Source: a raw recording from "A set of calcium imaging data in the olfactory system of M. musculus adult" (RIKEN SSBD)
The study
In vivo two-photon GCaMP imaging of the adult mouse olfactory system, from sensory neurons in the epithelium to their axon terminals in glomeruli and to mitral/tufted cells. The collection compares activity during nasal airflow (natural breathing, artificial sniffing or continuous flow) and during odors at several dilutions.

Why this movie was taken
It is one of a series pairing guaiacol or acetophenone with periodic or continuous airflow. Here the labels indicate guaiacol 1:1000 with continuous airflow instead of sniff pulses; the odor itself may be pulsed. The tissue is olfactory bulb, mitral/tufted cells (dendrites in glomeruli, inferred); the GCaMP variant is not recorded. Both panels show the same 509 x 24 µm strip, 0.66 µm per pixel. Top: fluorescence in gray. Bottom: dF/F against the mean of 47-52 s, with black no change, red to yellow to white increases, and blue to cyan decreases. The 207 frames, 0.106 s apart (each the mean of 3 scans), cover 47.0-68.8 s of a 76 s recording. Odor onset is not recorded; about 54 s is inferred from other trials. The dF/F is blurred (4 µm), and motion and bleaching are uncorrected.

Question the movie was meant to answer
Does fluorescence along the strip change around the presumed odor time under continuous airflow, and if so where, when and in which direction?

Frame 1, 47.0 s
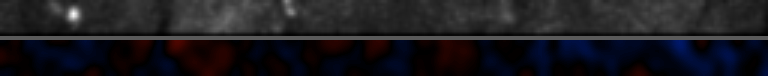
Mitral and tufted cells, the output neurons of the olfactory bulb, are probably what this strip samples, largely through their apical dendritic tufts. In the mouse bulb, sensory neurons sharing one receptor converge on a glomerulus and release glutamate onto these tufts, while periglomerular and other interneurons inhibit both the terminals and the tufts. GCaMP brightens when calcium enters through voltage-gated channels and NMDA receptors, so it follows spiking and synaptic drive with a lag of tenths of a second or more. Sniffing normally delivers odor in pulses, and airflow alone can drive some sensory neurons mechanically. Steady flow removes that rhythm, so the test is whether guaiacol excites or suppresses particular glomeruli without it.

At 47.0 s, within the reference period and before the presumed odor, the tissue appears to be at rest. Diffuse neuropil glows in broad patches that may be separate glomeruli, with a dark gap that could be a vessel or a border. A compact bright body about 10 µm across may be a soma or a thick dendrite; its brightness could reflect high expression or resting calcium. The dF/F shows only weak, scattered rises and falls, which spontaneous activity, noise or slight tissue motion could each produce.

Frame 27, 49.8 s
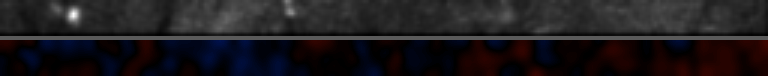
The tissue is still in its reference state, with no lasting rise or fall, but the background activity is more organized than the scattered fluctuation noted at 47.0 s. Two broad neuropil patches, roughly 65 and 115 µm across and so glomerulus-sized, each brighten and dim weakly as a unit. The larger one rises first and most, by about 13% at 47.2-47.3 s, while the smaller stays near baseline. Both dip near 48.0 s, the larger rises again near 48.4 s, and the smaller one rises largely by itself near 49.4 s. By 49.8 s only faint residual differences remain.

Pixel noise would not be expected to follow these borders, and the independent rises argue against a purely global change in brightness. Probably, spontaneous sensory input or shared excitation among sister mitral/tufted dendrites makes each tuft fluctuate together, though slight axial motion could also modulate the brighter neuropil. The compact bright body shows no clear calcium transient. Because the patches fluctuate before the presumed odor, a guaiacol response would have to be larger or longer than these brief swings.

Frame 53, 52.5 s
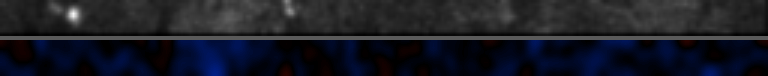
The mitral/tufted network is still in spontaneous activity, with no sustained change before the presumed odor. Both glomerulus-sized patches brighten together at 50.2 s, the smaller by about 10% and the larger by half that, and together again at 50.8 s, while the neuropil between them stays near baseline. The smaller patch then swings largely by itself, dipping by about 12% at 51.9-52.0 s and rising by about 10% at 52.3 s.

The two patches can therefore fluctuate either together or separately. A joint rise could come from common drive, such as airflow-evoked sensory input or centrifugal modulation, while solo swings would fit input private to one glomerulus. They do not follow a regular sniff-like beat, as steady airflow would predict. A rise lasting under about half a second suits a short burst of calcium entry, but a brief axial shift could also brighten the denser neuropil. By 52.5 s a faint dip extends beyond the patches, deepest in the smaller one. Its spread makes drift, bleaching or a general lull as plausible as glomerular inhibition. The compact bright body again shows no clear transient.

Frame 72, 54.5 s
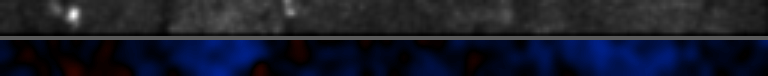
The larger glomerulus-sized patch has settled into a weak but sustained dip, while the smaller patch keeps fluctuating. The larger one stays mostly below its reference from about 52.8 s to 54.5 s, longer than its earlier brief swings. The smaller one dips until about 53.1 s, is near or slightly above baseline at 53.6 and 54.2 s, and dips at 53.9 and again, more fully, at 54.5 s.

The neuropil between the patches stays closer to baseline, which weakens the case for uniform bleaching or a general lull raised at 52.5 s, though slow axial drift could still dim the patches selectively. Probably, less spontaneous input or more periglomerular inhibition lowers calcium in the larger patch's tufts. Because its decline began before the presumed odor near 54 s, it cannot yet be attributed to guaiacol, and the smaller patch's joint dip at 54.5 s is too new to judge. No excitatory response is visible, and the compact bright body shows no clear transient.

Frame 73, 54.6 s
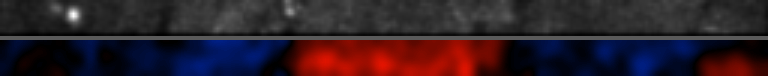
A strong, regional excitation has begun near the presumed odor time. Within one 0.1 s frame, the neuropil between the two dipping patches goes from near baseline to a rise of about 20%, across some 140 µm, stronger than the earlier swings. A smaller region at the far end, beyond the larger patch, rises more weakly at the same time. The in-between neuropil, used earlier as a quiet reference, is therefore probably glomerular itself, perhaps one large glomerulus or two neighbours.

Probably, sensory axons release glutamate onto these mitral/tufted tufts, and calcium enters through NMDA receptors and voltage-gated channels. The sensory trigger may be guaiacol, but it could also be a change in airflow: when the same strip receives periodic airflow, this in-between neuropil pulses before any odor, and airflow alone activates many glomeruli (PMC13116878). The sharp borders and the compact bright body's stable position argue against sideways motion, though not an axial shift.

Both flanking patches stay below baseline. Lateral inhibition could help hold them there, but their dips came first, so this activation did not start them. One frame cannot show whether the response lasts.

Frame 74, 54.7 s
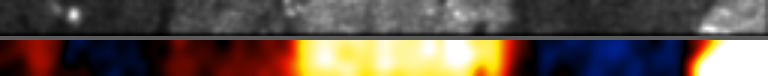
Guaiacol-timed excitation is growing steeply and splitting the strip into glomerulus-like units. Within 0.1 s, calcium in the in-between neuropil climbs from a moderate rise to near the top of the dF/F scale. The far-end region overtakes it and saturates, with a curved edge that suits a glomerulus cut off by the strip's end. Both now stand out in raw fluorescence too, and so large an increase confined by sharp borders makes an axial shift unlikely. Probably, many sensory axons of the same receptor type are recruited almost together, and glutamate shared among sister tufts helps amplify the response.

The smaller patch reverses from a dip to a weak rise, so its dip at 54.5 s was not the start of sustained suppression. Weak guaiacol input, glutamate spillover or out-of-focus light from its bright neighbour could each explain this. The larger patch remains below baseline between two active regions, which fits lateral inhibition maintaining its earlier dip, or simply a lack of input. The compact bright body shows no matching rise.

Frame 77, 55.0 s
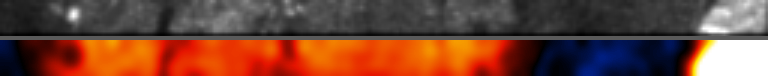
Guaiacol-timed excitation is now recruiting glomerulus-like units one after another, while the strongly driven in-between neuropil is already losing calcium signal. That neuropil holds its near-peak level to 54.8 s, then drops to a moderate rise by 55.0 s. The smaller patch jumps to a strong rise at 54.8 s, then weakens. The neuropil around the compact bright body climbs last, from a slight dip at 54.7 s to a moderate rise at 55.0 s. The far-end region stays saturated.

Because the smaller patch rose while its neighbour plateaued, the out-of-focus light suggested at 54.7 s cannot be its main source. Staggered onsets probably reflect different receptor sensitivities or local circuit delays; spillover remains possible. The rapid fall could come from periglomerular feedback inhibition or a brief spike burst, with indicator decay setting the minimum time.

The larger patch stays below baseline, so excitation remains selective. The compact bright body remains a low-change spot amid rising neuropil, although high resting fluorescence could mask a small transient.

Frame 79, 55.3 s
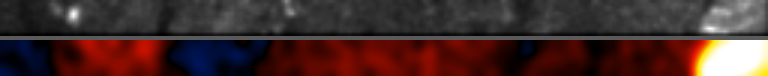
The first guaiacol-timed excitation is subsiding across most of the strip within about 0.2 s, and each glomerulus-like unit recovers at its own rate. The smaller patch falls fastest, to a weak rise by 55.1 s and slightly below baseline by 55.3 s. The in-between neuropil drops to a weak rise. The neuropil around the compact bright body, last to rise, keeps more of its signal. The far-end region still saturates the dF/F, but its raw fluorescence is dimming, so its response is past its peak too.

Probably, mitral/tufted firing has stopped or fallen sharply, because the drive came as a brief pulse or because periglomerular feedback inhibition curtailed it. This may be a pause rather than an end; one trough cannot tell. The smaller patch's undershoot fits inhibition outlasting the input, but is no deeper than its earlier spontaneous dips.

The larger patch moves the other way, from a dip to a faint, uneven rise, which argues against uniform dimming. Release from lateral inhibition or weak late input could explain it, though spontaneous fluctuation is equally possible.

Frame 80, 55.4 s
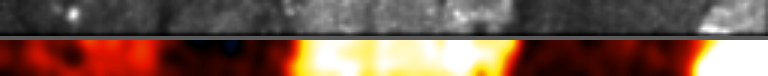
Guaiacol-timed excitation has restarted in a second synchronized burst. In one 0.1 s frame, the in-between neuropil goes from a weak rise to nearly saturated dF/F, steeper than its two-frame climb at 54.6-54.7 s and within the same borders. The far-end region, still saturated, brightens again in raw fluorescence.

Probably, many sister mitral/tufted cells fire together on renewed sensory input. External tufted cell bursting or release from feedback inhibition could contribute. The two rises lie about 0.6 s apart, which is the artificial-sniff interval used in the periodic trials of this series. Pulsed delivery of the odorized air is therefore a likely pacemaker even though the airflow is labelled continuous; residual breathing is less likely, because no such beat was visible before the odor. Two bursts cannot yet prove a rhythm.

The smaller patch returns only to about baseline and the larger stays faintly raised, so recruitment is selective at this moment. The neuropil around the compact bright body strengthens modestly.

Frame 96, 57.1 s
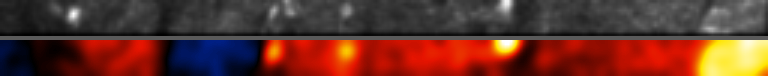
Guaiacol-timed excitation has become a regular train: the in-between neuropil peaks near 55.5, 56.0 and 56.6 s and falls close to a weak rise at 55.8, 56.4 and 57.1 s. A beat of about 0.6 s matches the series' artificial-sniff interval and was absent before the odor, so pulsed delivery of odorized air is the likeliest pacemaker, ahead of residual breathing or local circuit bursting. The smaller patch and the neuropil around the compact bright body follow about 0.1 s later. The smaller patch's pulses are much weaker than its first response and swing above and below baseline, which suggests adaptation or feedback inhibition there.

The larger patch rises when its neighbours fall and is clearly raised at 57.1 s, over a slowly climbing level. Late excitation would fit, as would alternating inhibition and release; pulse-linked axial motion remains possible.

Compact structures within and beside the in-between neuropil stay bright as it dims, and their trough level climbs from pulse to pulse. They are probably external tufted somata or thick dendrites clearing calcium slowly, though a lasting focal shift could also reveal them.

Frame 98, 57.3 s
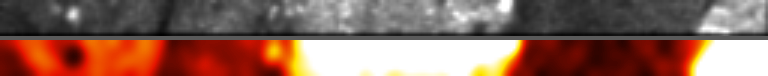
Guaiacol-timed excitation has restarted in another full burst in the in-between neuropil, on the same 0.6 s beat and about as strong as the two before it, so there is no sign of adaptation there. Between 57.1 and 57.2 s this neuropil goes from a weak rise to nearly saturated dF/F, and by 57.3 s it is almost uniformly saturated and clearly brighter in raw fluorescence. Probably, a new pulse of sensory glutamate recruits the sister tufts together, perhaps helped by external tufted bursting. The far-end region saturates in the same frames.

The other units join in order. The neuropil around the compact bright body rises at 57.2 s and strengthens at 57.3 s, while the smaller patch is still slightly dipped at 57.2 s and turns positive one frame later, repeating its lag of about 0.1 s. Weaker input or an added local synaptic step could delay it.

The larger patch falls from its clear rise as its neighbours fire, again out of phase. Lateral inhibition fits, but so would excitation that arrives late in each pulse. The compact bright body changes little, no more than stray light from its active surroundings could add.

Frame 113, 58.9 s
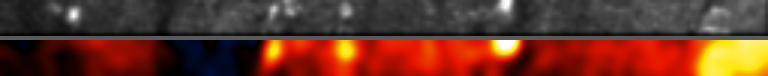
Guaiacol-timed excitation keeps pulsing without weakening: the in-between neuropil fires two more full bursts, peaking near 57.8 and 58.4 s, and falls to a weak-to-moderate rise at 57.6, 58.2 and 58.9 s. The constant 0.6 s beat and steady peaks point to a repeated external pulse that sensory terminals can still follow, and give no sign of adaptation here. The far-end region pulses with it, slightly less each time, so mild adaptation is possible there. Compact structures outlast the neuropil in each trough and start each new pulse from a higher level, which fits slow calcium clearance in somata or thick dendrites.

The flanking patches keep different phases. The smaller follows its in-between neighbour by about 0.1 s and dips in each trough. The larger peaks late, around the troughs, while its overall level keeps climbing. At 57.8 s it is still raised beside two saturated neighbours, so lateral inhibition alone does not explain its falls; a slow, late excitation or a different response phase fits better. Pulse-linked axial motion could contribute, but would not readily produce the climb.

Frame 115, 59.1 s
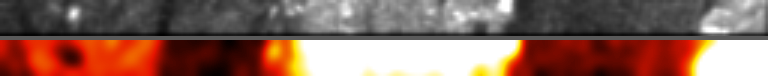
Guaiacol-timed excitation has restarted at full strength, the eighth burst on the same beat. Within 0.1 s the in-between neuropil goes from a weak-to-moderate signal to mostly saturated dF/F, and by 59.1 s it is almost uniformly saturated, matching the 57.3 s burst. It ignites across its whole width without a measurable delay between its sides and middle, which suits tufts driven by one common input. Probably, each pulse of odorized air renews glutamate release, and the lull between pulses is long enough for terminals and tufts to recover.

The far-end region saturates too, and the neuropil around the compact bright body rises over both frames while that body again changes little. The smaller patch is still slightly dipped at 59.0 s and only weakly positive at 59.1 s, keeping its late recruitment. The larger patch falls but stays above baseline.

The compact structure beside the smaller patch is low as its neighbour ignites, because its own peaks come about 0.2 s later. Slow calcium entry and clearance could explain this lag; axial motion alone would not readily produce so large a neuropil rise.

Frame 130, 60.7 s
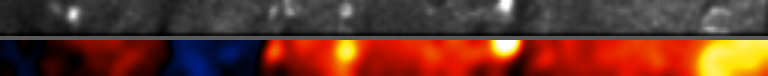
Guaiacol-timed excitation keeps pulsing without lasting adaptation, through two more full bursts peaking near 59.6 and 60.2 s. Between them the in-between neuropil falls to a weak-to-moderate rise at 59.4 and 60.0 s, and it is low again by 60.7 s. The ten bursts so far recur every 0.61 s on average. Such regularity, on the artificial-sniff interval and absent before the odor, strongly suggests pulsed delivery of the odorized air and leaves little need for residual breathing or local bursting as the pacemaker. Even the far-end region leaves saturation in these troughs.

The smaller patch is still dipped at 60.1 s as the neuropil rebuilds and turns positive by 60.2-60.3 s, again late. The compact structure beside it brightens and dims with a similar delay, so they may share input.

The two flanking patches do not strictly alternate: both are raised at 59.3 and 59.9 s, because the larger patch's pulses ride on a level that has kept climbing since about 55.1 s. Compact structures within and beside the in-between neuropil again outlast it, supporting slower calcium clearance.

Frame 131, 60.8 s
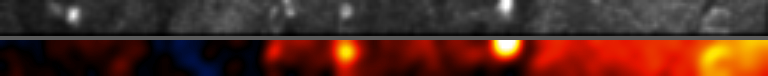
The guaiacol-timed train is failing to restart: the next burst is due at about this moment on the 0.6 s beat, but the in-between neuropil keeps falling. Within 0.1 s it loses half of its remaining calcium signal, going from a moderate to a weak rise, and the far-end region falls further below saturation. This is the same decay as after earlier bursts, with a time constant near 0.2 s, so it needs only an end to firing and ordinary calcium and indicator clearance. Probably, the pulsed drive has stopped or skipped a beat.

The larger patch barely declines and is now more active than the in-between neuropil. Its calcium therefore need not follow its neighbour's; a later response phase, slower clearance or release from inhibition could sustain it. The smaller patch's dip shallows toward baseline while the neuropil around the compact bright body sinks toward it, arguing against uniform dimming.

The compact structures within and bordering the in-between neuropil remain strongly raised, one still saturated. Slow somatic or dendritic clearance still fits.

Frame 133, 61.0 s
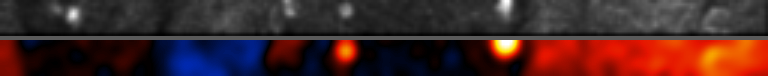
The guaiacol-timed excitation has now drained from the in-between neuropil, which reaches baseline and patchily slips just below it by 61.0 s, its deepest trough since the response began. Probably, firing in these tufts has stopped and residual calcium has cleared. About 0.75 s have passed since the last peak near 60.2 s, so one beat of the 0.6 s train is missing, which suggests that the pulsed odor drive has ended after ten pulses and about six seconds.

The smaller patch reverses the recovery noted at 60.8 s, dipping across nearly its whole width. Lingering periglomerular inhibition or lost tonic input could cause this, as could an axial shift. The larger patch holds its moderate rise and the far-end region, though weakening, stays active, so the silence is selective. A weak rise also appears at the opposite end, beyond the compact bright body, off the earlier beat.

The compact structure within the silent neuropil fades gradually, supporting slow calcium clearance. The one bordering the larger patch stays strongly raised and fades in the same gradual way.

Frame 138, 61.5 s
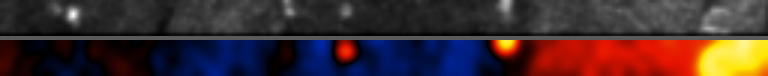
Guaiacol-timed activity has become uncoupled: the far-end region rises again while the in-between neuropil, until now its partner, stays silent. The far-end signal climbs from 61.0 to a peak at 61.3 s, about half the height of its earlier pulses, then loses roughly a quarter by 61.5 s. It comes about one second after the previous in-between burst, off the 0.6 s beat, and a repeat of this trial shows the same late rise. An odor-offset response therefore fits well, as seen in some juxtaglomerular neurons (PMC3578271); a change in airflow when the odor is switched off, or lingering guaiacol on sensitive receptors, could also drive it.

The in-between neuropil sinks into a weak, nearly uniform dip from 61.1 s. The repeat trial shows this dip too. Post-burst inhibition or a fall in tonic sensory glutamate is therefore more likely than chance drift or bleaching. The smaller patch's dip shallows by 61.2 s, then persists weakly, while the larger patch stays moderately raised without following the far-end rise.

Both compact structures fade gradually; even the bordering one has lost most of its peak signal. This favors slow calcium clearance over continued firing there.

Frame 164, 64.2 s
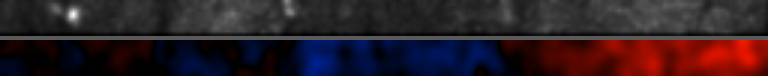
The guaiacol-timed bursting has probably ended, leaving slow recovery and weak fluctuations. The in-between neuropil stays below baseline with no new burst, deepest at about -12% near 62-63 s and already shallowing to about -8% by 64.2 s. Bleaching would not reverse, so a fading after-inhibition or a slow return of tonic sensory drive fits better. The compact structure within it fades smoothly to baseline by about 62.4 s, and the one bordering the larger patch nearly does by 63.8 s. Their decay time constants of about 0.9-1 s, against about 0.2 s in the neuropil, suggest calcium clearance from larger compartments after firing stopped, and weaken the idea of a lasting focal shift exposing them.

The far-end region drops quickly by 61.9 s, then declines more slowly, with a small rebound near 63.4 s, to a little above the larger patch's level. The larger patch fluctuates around a rise of about 20%, easing to 15% at 64.2 s, while the smaller patch hovers between baseline and dips of up to 17%.

The larger patch's persistent rise could be tonic activity after release from inhibition, or slow clearance. A repeat trial shows the same long rise, which makes chance drift or tilt an unlikely cause.

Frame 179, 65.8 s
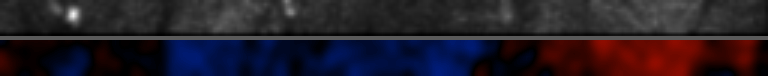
The last guaiacol-timed excitation is draining from the far-end region, while the larger patch keeps a rise of about 12-19%. The far-end signal falls unevenly, with partial rebounds at 64.8 and 65.6 s, and is near baseline across most of the region by 65.3 and again by 65.8 s. A small spot near the strip's end holds on longest. Probably, firing in these tufts is fading to weak residual activity as sensory drive ends and calcium clears.

The larger patch's rise now stops close to its border with the far-end region, so light or glutamate spreading from that neighbour is unlikely to sustain it. This border also weakens a smooth tilt as the cause, leaving tonic activity after release from inhibition as the likelier reading, since the same slow rise recurs in a repeat trial.

The smaller patch dips more fully at 64.8-65.3 s, shallows at 65.6 s and dips again, so it still fluctuates. The in-between neuropil stays weakly below baseline with no burst, but its dip keeps shallowing, from about -9 to -7%. That slow recovery supports an ended response and argues against bleaching.

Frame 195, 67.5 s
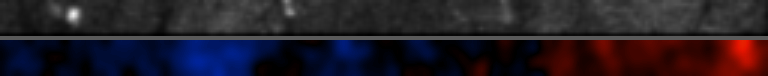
The far-end region still produces weak calcium rises, so the draining I described at 65.8 s was not its final silence. A narrow part near the strip's end brightens at 66.2-66.4 s, falls to a weak rise by 66.7-67.0 s, and recovers by 67.5 s, always far below the odor-time bursts. The rises are probably residual or spontaneous activity in a few tufts or a thick dendrite, perhaps paced by remaining respiratory drive. Slight axial motion of a small bright structure could look similar.

The larger patch gradually loses its long rise and is only weakly raised by 67.5 s. Tonic drive or release from inhibition is probably fading there, although a focal shift could be reversing instead.

The smaller patch recovers close to baseline around 66.2-66.4 s, then stays dipped from 66.7 s. Meanwhile the in-between neuropil's weak dip shallows patchily toward baseline without a burst. That recovery weakens bleaching as the cause of its dip and fits post-burst inhibition wearing off, or drift.

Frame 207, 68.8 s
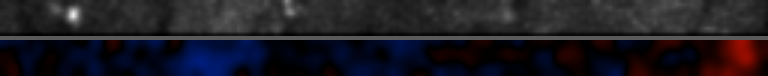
The mitral/tufted network is returning to weak background activity, with no new guaiacol-like burst. The larger patch holds its weak rise until about 67.8 s, then loses it gradually and is close to baseline by 68.8 s. Tonic drive or release from inhibition has probably faded there, though a reversing focal shift would look similar. The far-end tufts drop within 0.2 s and partly recover at 68.8 s. Their recent rises are about 1.2 s apart, too few to establish a rhythm.

The smaller patch stays dipped by about 10%, most deeply at 68.4 s; lasting inhibition or drift could hold it there. The in-between neuropil nears baseline, completing a slow recovery from its dip of about -12% near 62-63 s. Bleaching cannot reverse, so that dip was probably real suppression or lost tonic drive that wore off over several seconds.

Overall, selective excitation appeared near the presumed odor time as ten pulses about 0.6 s apart, strongest in the in-between and far-end units, followed by a weak, recovering dip in the in-between unit. The regular beat suggests that the odorized air was pulsed, although the airflow is labelled continuous.

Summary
Mouse mitral/tufted dendrites receive glutamate from sensory axons in glomeruli, while interneurons inhibit both partners. GCaMP reports the resulting calcium, with a lag. From 47 to 54.5 s, glomerulus-sized neuropil patches fluctuated weakly, together or separately, without a regular beat. At 54.6 s the in-between neuropil, about 140 µm wide, and the far-end region became active; by 54.7 s their dF/F was near or at saturation. The in-between neuropil then fired ten bursts, peaking every 0.61 s from 54.7 to 60.2 s; after a smaller first one they kept their height. The smaller patch and the neuropil around the compact bright body followed about 0.1 s later, and the smaller patch weakened after its first response. The larger patch peaked late in each cycle on a slowly climbing level. Pulsed sensory drive probably recruited sister tufts together, with calcium clearance and inhibition shaping the troughs. By 61.0 s the in-between neuropil was silent and then dipped by about 12%, recovering over several seconds. The far-end region rose once more at 61.3 s, then faded unevenly. Compact structures lost calcium with a time constant near 1 s. The larger patch stayed raised until about 67.8 s.

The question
The movie answers this largely. Fluorescence clearly changes near the presumed odor time: the 54.6-54.7 s frames show steep increases in the in-between and far-end regions, visible in raw fluorescence too. Weaker pulsed rises reach the smaller patch and the neuropil around the compact bright body, and a slow rise builds in the larger patch. Strong activity ends by about 61.0 s in-between and later at the far end. A weak decrease follows in the in-between neuropil from 61.1 s; it recovers by 68.8 s and recurs in a repeat trial, so bleaching does not explain it. The smaller patch's late dip, about 10%, does not recover and is less certain. What guaiacol itself adds differs by unit. In a periodic-airflow trial of the same strip, the in-between neuropil pulses equally with and without guaiacol, so airflow pulses may drive it here, as airflow does many glomeruli (PMC13116878). The far-end region pulses strongly there only with guaiacol, so odor is its likelier cause. Odor timing is not recorded.

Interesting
1. Ten bursts recurred 0.61 s apart despite an airflow labelled continuous, with no such beat before the odor. This is the artificial-sniff interval of the series, and the repeat trial shows the same train. Pulsed delivery of the odorized air is the likeliest pacemaker, rather than breathing or local bursting. I am confident of the rhythm, less so of how it was delivered. Record flow and odor concentration, and give clean-air pulses over steady flow.

2. The far-end region rose at 61.3 s, off the beat, while its former partner stayed silent, and did so again in the repeat. An odor-offset response, a flow change at switch-off or inhibition of the in-between tufts could explain this. The uncoupling is clear, its cause uncertain. Vary odor duration, switch clean air alone, then block GABA receptors locally.

3. Compact structures, probably external tufted somata or thick dendrites, outlasted the surrounding neuropil, with a time constant of 0.9-1 s against 0.2 s, and their calcium built up across pulses. Slow clearance or prolonged firing could cause this. I am confident of the lag, but less so of their identity. Cell-type labelling and electrical recording would test it.

